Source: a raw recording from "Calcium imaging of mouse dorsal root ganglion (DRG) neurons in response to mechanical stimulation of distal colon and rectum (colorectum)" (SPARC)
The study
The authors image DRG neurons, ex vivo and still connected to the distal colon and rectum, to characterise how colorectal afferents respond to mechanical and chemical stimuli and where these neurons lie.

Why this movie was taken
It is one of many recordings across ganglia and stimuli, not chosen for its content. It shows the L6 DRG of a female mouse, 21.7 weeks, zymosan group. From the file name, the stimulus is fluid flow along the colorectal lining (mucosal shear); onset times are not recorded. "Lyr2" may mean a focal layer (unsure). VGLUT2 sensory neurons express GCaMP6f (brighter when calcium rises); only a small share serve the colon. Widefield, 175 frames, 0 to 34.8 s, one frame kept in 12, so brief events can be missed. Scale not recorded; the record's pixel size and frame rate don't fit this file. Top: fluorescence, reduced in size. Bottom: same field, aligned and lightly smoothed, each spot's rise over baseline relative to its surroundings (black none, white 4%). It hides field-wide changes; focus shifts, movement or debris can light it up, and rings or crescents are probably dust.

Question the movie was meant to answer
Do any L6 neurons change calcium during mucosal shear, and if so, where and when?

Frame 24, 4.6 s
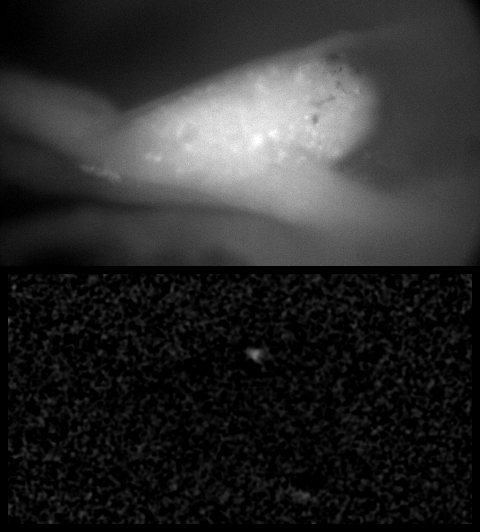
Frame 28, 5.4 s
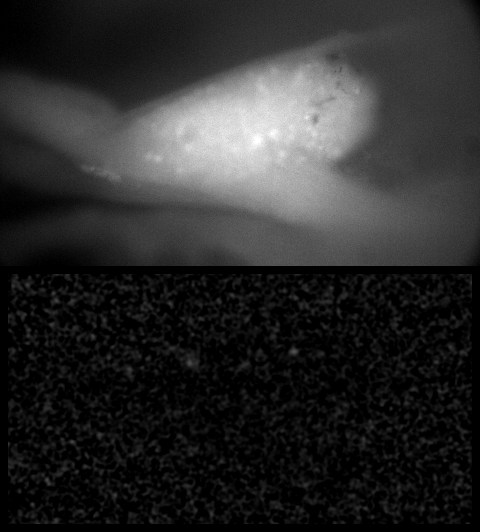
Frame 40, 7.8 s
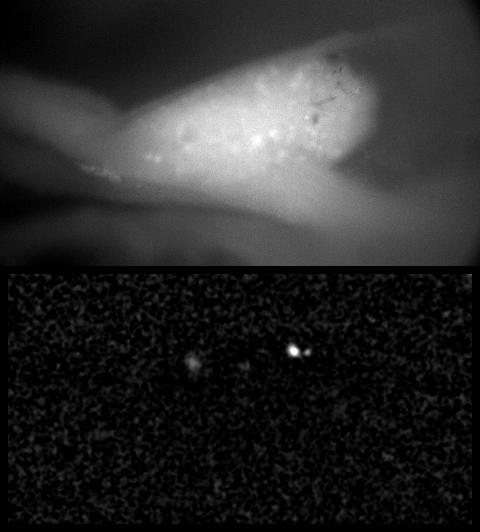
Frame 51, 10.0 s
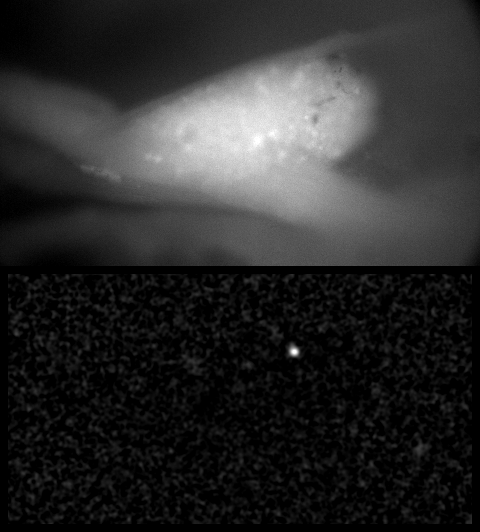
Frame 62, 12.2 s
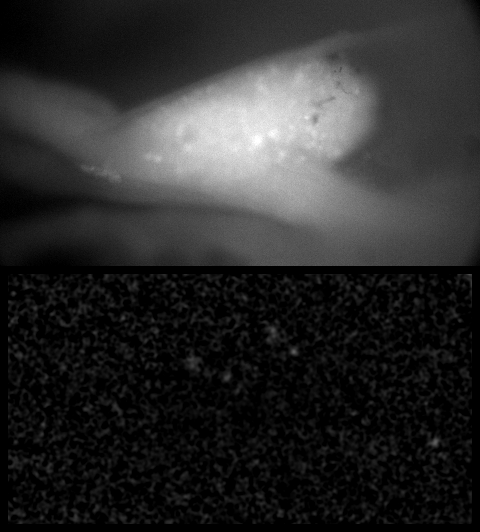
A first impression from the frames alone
Long calcium load that begins just after the tissue jolt, in a cell silent before it. Seen: the site is absent through 4.8 s, faint at 5.4 s, bright at 6.8 s, still bright at 10.8 s and nearly gone at 12.2 s. It stays compact and fixed while the tissue-position markers hold steady. Established: GCaMP6f clears within about a second or two of a few spikes, so a bright phase of over four seconds implies repeated firing. Inference: this is the best candidate for a flow-driven colorectal afferent. The roughly one-second delay before the steep climb could mean flow reaching a distal receptive field, or summation of spikes. One trial without a flow marker cannot establish the cause.

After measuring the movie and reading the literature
Same nerve cell responds in five gut-stimulus recordings
One nerve cell is quiet for five seconds, brightens shortly after a tiny tissue twitch and stays bright for about five seconds, and it brightens at a similar time in all five recordings opened from that ganglion, whether the gut was flushed or (probably) stretched; the actual stimulus times are not recorded.

What cannot be tested comes first: there is no valve or pressure record, no run without stimulus and no label from the colon. That gut flow causes this signal is inference.

The signal itself is real. A small neuron in the broad half of this L6 ganglion is flat until the tissue steps by a fifth of a pixel at 5.0 s, then rises to 7.1%, stays above half height for 5.2 s and falls by about 12 s. I measured it in the deposited fluorescence, not the smoothed lower panel. Keeping one frame in twelve can hide spikes and blur onset, but cannot create a five-second plateau. Image shift or blur predicts at most a quarter of a percent, and none of 387 other sites exceeds 1.5%.

Two details change. The delay after the jolt is 0.2 to 1 s depending on smoothing, so it supports no argument about flow reaching a distant ending. And smaller transients follow until about 24 s.

The reader had one trial. The same registered cell rises more than 3% at 5-10.2 s in five of five recordings of this ganglion (three shear, two probable distension), against none of 193 random sites. Of 29 active sites, only this cell does so. Leaving out the movie that defined the cell and window, shuffled timing gives p = 0.001-0.002 for four movies. Limits matter: the two other shear movies alone give p = 0.065, and three of those four are not significant singly. Small bumps precede onset in two movies.

Traction is only partly excluded. Four of four jolts in Lyr2 distension and a late one in Lyr1 shear leave the cell quiet, but two of three in Lyr3 distension coincide with bouts of about 4%. Those may be pressure steps moving tissue and exciting the ending together.

The best reading is a colorectal mechanoreceptor excited near stimulus onset. Answering both stimulus types fits the muscular-mucosal class, though a low-threshold muscular cell excited by the valve's pressure step fits nearly as well, since shear is driven from pressure columns. Its own decay constants of 0.7-1.5 s support repeated firing.

The nearest paper I opened, PMC6513768, reports 791 colorectal afferents by the same method, 18.4% of the L6 ones muscular-mucosal, and describes typical shear responses. What remains new is one cell in one zymosan-group mouse, followed through three focal layers. Its weakening across distension bouts (two of two movies) is the only odd feature, and step order is unknown.

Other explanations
1. Spontaneous bursts that happen to fall near 5 s (about 8%). For: pre-onset bumps and late transients; two other shear movies alone p = 0.065. Against: four-movie p = 0.001-0.002 without the main movie; 5 of 5 against 0 of 27 active sites other than A and B at even 1.5%. Circular shifts assume independent runs and are coarse for slow traces.
2. Motion or focus artefact (about 1%). For: a jolt precedes the main event; Lyr3 distension bouts follow 2 of 3 jolts. Against: predicted size at most 0.25%, compact spot, flat annulus.
3. Traction on ganglion or nerve rather than gut endings (about 6%). For: responses follow the onset jolts in 2 of 2 shear movies and 2 of 3 jolts in Lyr3 distension (frames 94 and 126, about 4% each). Against: 0 of 4 jolts in Lyr2 distension and 0 of 1 late jolt in Lyr1 shear (frame 55) evoke it, and the first bout in each distension movie starts without a detected jolt.
4. A low-threshold muscular afferent responding to the pressure step when the valve opens, not to shear (about 35%; a form of stimulus-driven afferent). For: shear is driven from hydrostatic columns, and it fires in distension runs. Against: firing lasts seconds in Lyr2 and Lyr3 shear. Not separable without pressure.

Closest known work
Nearest: PMC6513768 (opened at passages): same laboratory and preparation, 791 colorectal afferents, 90.8% in L6, 18.4% of the L6 ones muscular-mucosal; Fig 3C described as a typical response to luminal shear. Same: cell type, indicator, stimuli. Left as new: only this one cell in a zymosan-group mouse, followed through three focal layers.
PMC7991386 (opened at passages): system and classification used; as above.
PMC6288476 (review, opened at passages): pelvic muscular/mucosal afferents respond to low-threshold distension and light mucosal distortion; same class, not this imaging.
PMC11017743 (not opened; abstract opening only): spontaneous GCaMP transients in L4 DRG during inflammation; bears on rival 1.
PMC3791392 (not opened): stretch-activated firing imaged in colon endings.

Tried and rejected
Motion and blur simulation: too small. Random-site nulls: none comparable. My first five-movie p of 5e-5 became 2e-4 on rerun with more shuffles, and included the movie that defined the window; replaced by the four-movie p of 0.001-0.002. Shear-only p of 0.008 included the main movie; without it, 0.065. A/B trace correlation: mixed, -0.02 to 0.65; site B exceeds 3% in only 1 of 5 movies. L5 movie as replicate: unusable, 176 spots dominated by simultaneous jumps. Search for a paper on the zymosan or chemical data set: none found.

